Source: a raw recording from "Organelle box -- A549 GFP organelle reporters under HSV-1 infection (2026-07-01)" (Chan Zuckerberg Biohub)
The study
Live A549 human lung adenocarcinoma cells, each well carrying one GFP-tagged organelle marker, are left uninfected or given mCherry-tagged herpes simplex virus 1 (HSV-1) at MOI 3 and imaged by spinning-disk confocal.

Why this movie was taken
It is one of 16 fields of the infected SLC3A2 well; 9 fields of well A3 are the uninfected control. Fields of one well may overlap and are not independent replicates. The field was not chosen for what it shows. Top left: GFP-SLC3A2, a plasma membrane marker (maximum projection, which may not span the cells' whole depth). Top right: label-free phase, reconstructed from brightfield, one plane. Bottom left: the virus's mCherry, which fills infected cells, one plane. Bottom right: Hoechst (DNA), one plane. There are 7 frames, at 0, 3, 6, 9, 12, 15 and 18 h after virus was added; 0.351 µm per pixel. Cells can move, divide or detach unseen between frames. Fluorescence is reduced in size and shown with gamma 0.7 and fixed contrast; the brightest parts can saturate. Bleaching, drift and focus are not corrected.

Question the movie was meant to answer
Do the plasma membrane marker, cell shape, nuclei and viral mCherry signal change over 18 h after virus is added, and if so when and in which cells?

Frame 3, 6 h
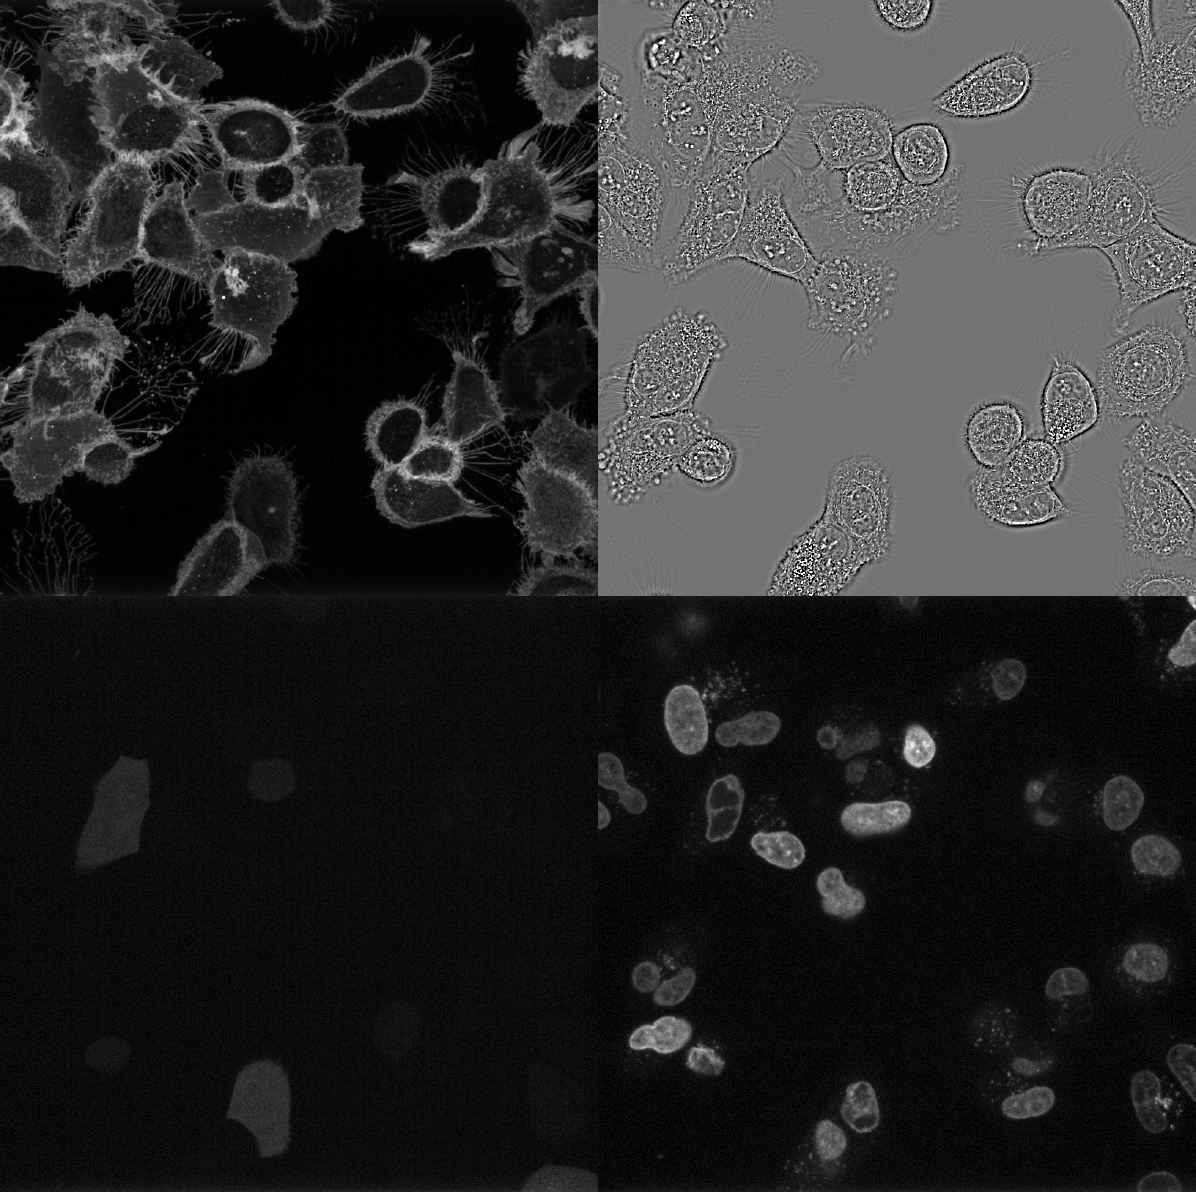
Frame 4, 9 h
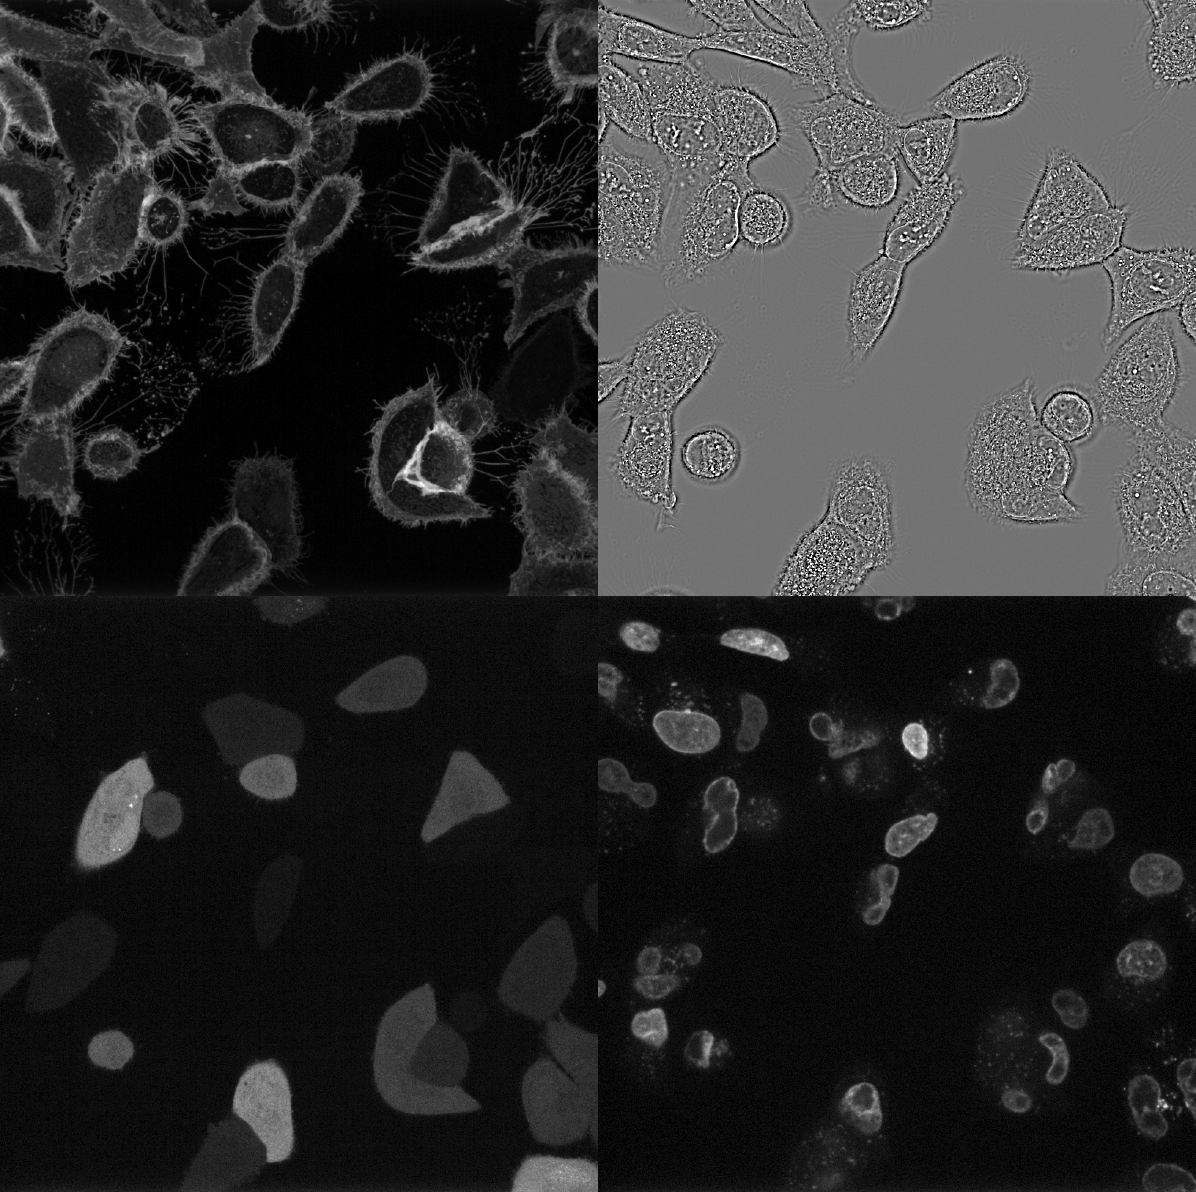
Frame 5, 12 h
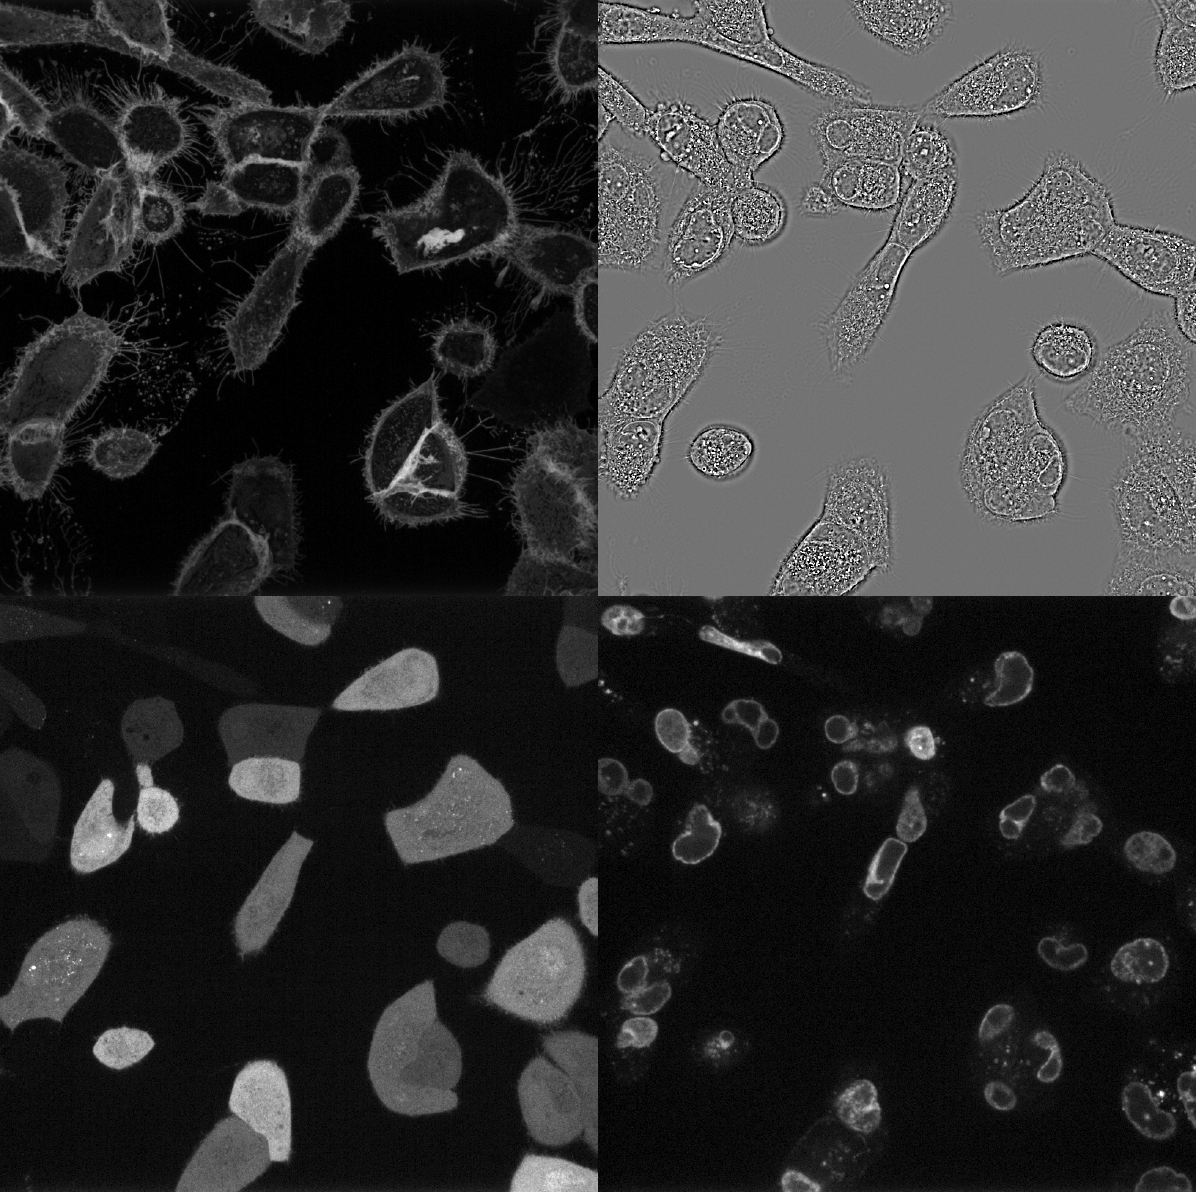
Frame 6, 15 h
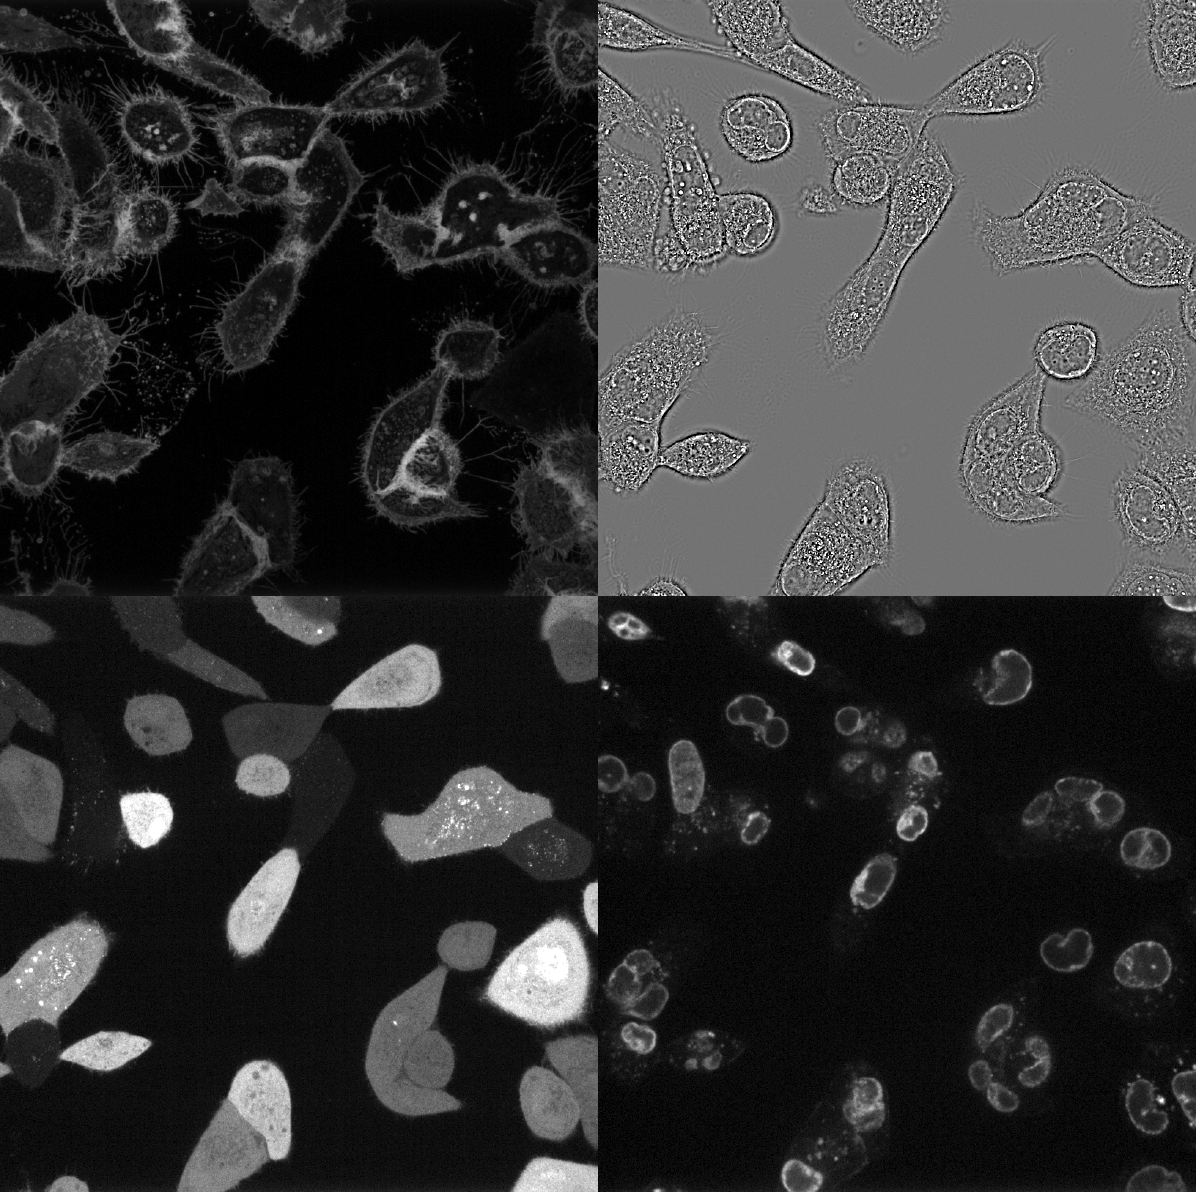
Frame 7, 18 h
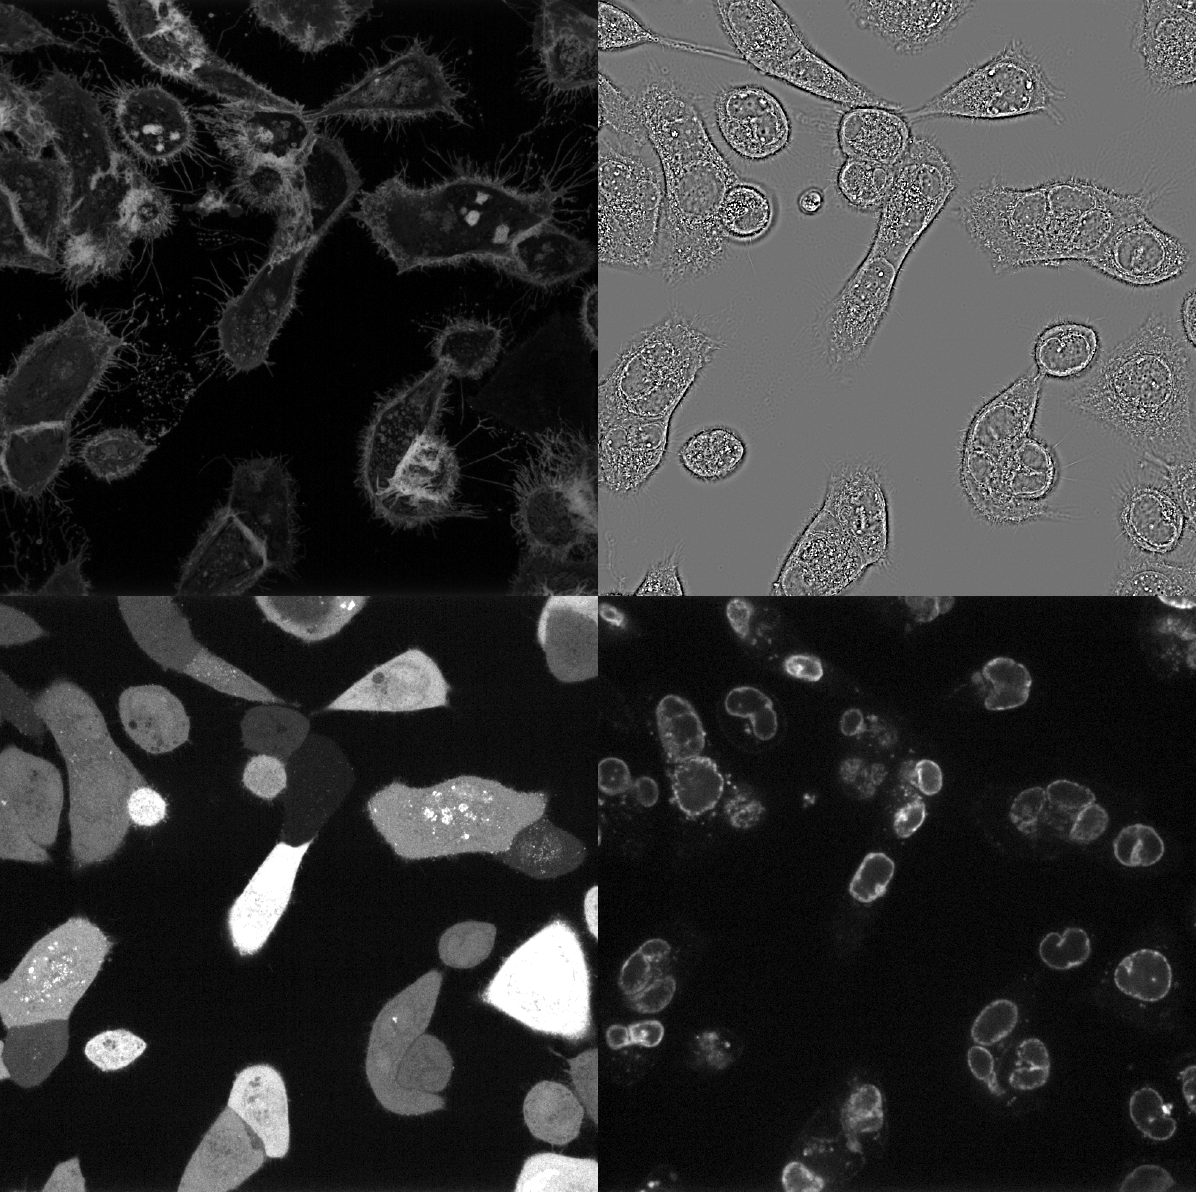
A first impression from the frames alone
Late starters overtake early ones, and reporter levels plateau at cell-specific heights. The lower-centre cell is among the first positive at 6 h, yet it rises little after 12 h and is not the brightest at 18 h. The lower spindle and the large right-hand cell are near background at 6 h and faint at 9 h, but largely saturate by 18 h. The crescent and the upper-right tapered cell flatten at intermediate levels by 12-15 h. Onset time and final output are therefore separable, and early entry or high genome dose alone would not simply predict this order. As inference, early cells may hit a limit such as host shutoff, virus-induced damage or restricted synthesis, while late cells may enter a more productive state. Cell volume and a single imaging plane could contribute.

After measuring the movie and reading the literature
Some late-lighting infected cells end up brightest
In herpes-infected lung cells, two cells that began making the virus's red protein about three and a half hours after the earliest ones still ended up brighter, but this happened in only 2 (possibly 3) of 12 late cells compared with early ones, and has been described before for this virus.

First, what could not be tested: whole-cell reporter amount, viral genome number and the cause of fast or slow accumulation. mCherry is one plane, clipped at the top, sampled every 3 h, from one well.

HSV-1 does not start in every cell at once, and each cell then accumulates viral reporter at its own rate. I undid the display gamma, subtracted background and followed cells. The named overtaking is real. The lower-centre leader, clear at 6 h, reaches 0.69 of saturation by 18 h. The spindle and the large right-hand cell, at background at 6 h and 0.012 and 0.046 at 9 h, reach saturation, crossing a common threshold about 3.5 h later than the leader. Clipping can only understate their lead; intensity times area in the plane keeps the order. Edge sharpness gives no sign of focus loss.

It is not common. In this field 3 of 8 late cells end above all 5 early cells, one of them possibly confused with a vanishing neighbour; in two other fields, 0 of 4 do. Over 26 clean tracks in four fields, earlier onset tends to go with a higher 18 h level, but zero is not excluded (rho -0.37, p=0.07). Level at 9 h predicts level at 12 h well (0.79) and 18 h poorly (0.30), or 0.12 without edge cells. Against full separability, intensity times area at 9 h does predict 18 h (0.40, p=0.044).

The proposed ceiling on early cells is not supported. The leader gains another third after 12 h; an early edge cell reaches 0.82; and near-flat behaviour from 15 to 18 h is seen in 5 of 10 early and 10 of 16 late cells. The crescent's plateau probably reflects fusion: cells separate at 6 h later share one even mCherry outline with several nuclei. Data reduction could therefore produce some plateaus (single plane, clipping), but not the two overtakings. GFP's maximum projection plays no part in the mCherry measurement.

The record has no paper. Cohen and Kobiler already described HSV-1 cells that began late, then accumulated fast and moved from the lowest to the highest fluorescence group, arguing against later genomes and proposing a protein threshold (PMC5161387). A later paper says onset is not always indicative of expression level although the two correlate (PMC5671993). The present data agree with both; only the A549, MOI 3 setting is left as new.

Conclusion: observation right for two named cells; separability of onset and output partly supported, as a loose relation with exceptions; mechanism untested.

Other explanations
1. Saturation or gamma: excluded for the overtaking (linearised; clipping hides a larger lead). Probability 0.02.
2. Single plane, thickness or focus: Hoechst and phase edge sharpness do not fall over time, though this is a coarse test and Hoechst edges sharpen as chromatin moves to the rim. The right cell looks flat in phase and doubles its area while brightening more than 20-fold. No mCherry stack exists here, so whole-cell amount is untested. Probability 0.05 as cause of overtaking; more for shrinking round cells.
3. Fusion or mixing: crescent and probably the upper-right large cell; about 0.6 that it contributes to the crescent's plateau. No bright neighbour is seen merging into the two secure overtakers; 0.05 there. It remains possible for the third.
4. Early cells hit a ceiling (shutoff, damage): measured slowing is not peculiar to early cells. Gain under 10% from 15 to 18 h in 5 of 10 early and 10 of 16 late cells, though saturation at 18 h falsely flattens the right cell. This goes against the first reader's mechanism, without excluding damage in individual cells. Probability as the reason for the order 0.1.
5. Wrong tracking over 3 h gaps: right cell unambiguous (one nucleus, very low GFP throughout); spindle link from 9 to 12 h plausible, with a change of shape. Probability 0.03 that both fail.
6. Genome dose or delayed entry: untested; PMC5161387 argues against later genomes.

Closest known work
Nearest: PMC5161387 (opened; Cohen & Kobiler 2016), single-cell live imaging of mCherry HSV-1 for 16-18 h, Vero cells, MOI 10-100.
- Same: its Discussion describes cells moving from the lowest to the highest group, "in which the fluorescence initiated relatively late, but once initiated, it accumulated fast". It argues later genomes are unlikely and speculates about a viral protein threshold. High-to-low movers are put down mostly to cytopathic effect and loss of focus. Cells with high basal host-promoter expression less often express virus strongly. Text and captions suggest Fig 2B-E plots this.
- Differs: fewer than 10% moved lowest to highest at MOI 100; 2 of 9 between terciles here, with other bins and times, so not comparable.
- Left as new: only the setting (A549, MOI 3).

PMC5671993 (opened at passages): HSV-1 mCherry onset varies by more than 3 h; onset "is not always indicative of the levels of expression" but the two correlate (Supplementary Fig 3, not seen). Same question and answer.

PMC10901367 (passages): early-signal onset weakly predicts late-signal onset (R2 about 0.22); timing, not final level.
PMC6570482 (passages): variable timing and rate of ICP4 expression; cell-cycle effect.
PMC7326776 (passages): faster ICP4 kinetics without higher steady state; drug-driven.
PMC8100109, PMC4713429 (passages): per-cell maximum and timing in poliovirus and VSV.

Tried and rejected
- First watershed over-split cells; replaced by merged regions linked by overlap. Nine mislinked, edge-cut or fused tracks dropped by eye and the spindle added by hand. Sensitivity: reversals 17/67 pairs clean, 30/103 with all tracks, 14/40 without edge cells; with intensity times area 23/67, 36/115 and 15/38. Pairs share cells and are not independent; larger integrated counts partly reflect area.
- Needed but not possible here: unsaturated stacks, genome number, DNA content, finer time steps, a second well.
- Cell area as predictor of 18 h brightness: none (rho -0.03).
- GFP as predictor: not significant.
- Positive at 6 h as predictor of 18 h level: rho 0.00 in 26 cells, mostly noise-level values at 6 h.
- Field overlap: none evident by strip matching.

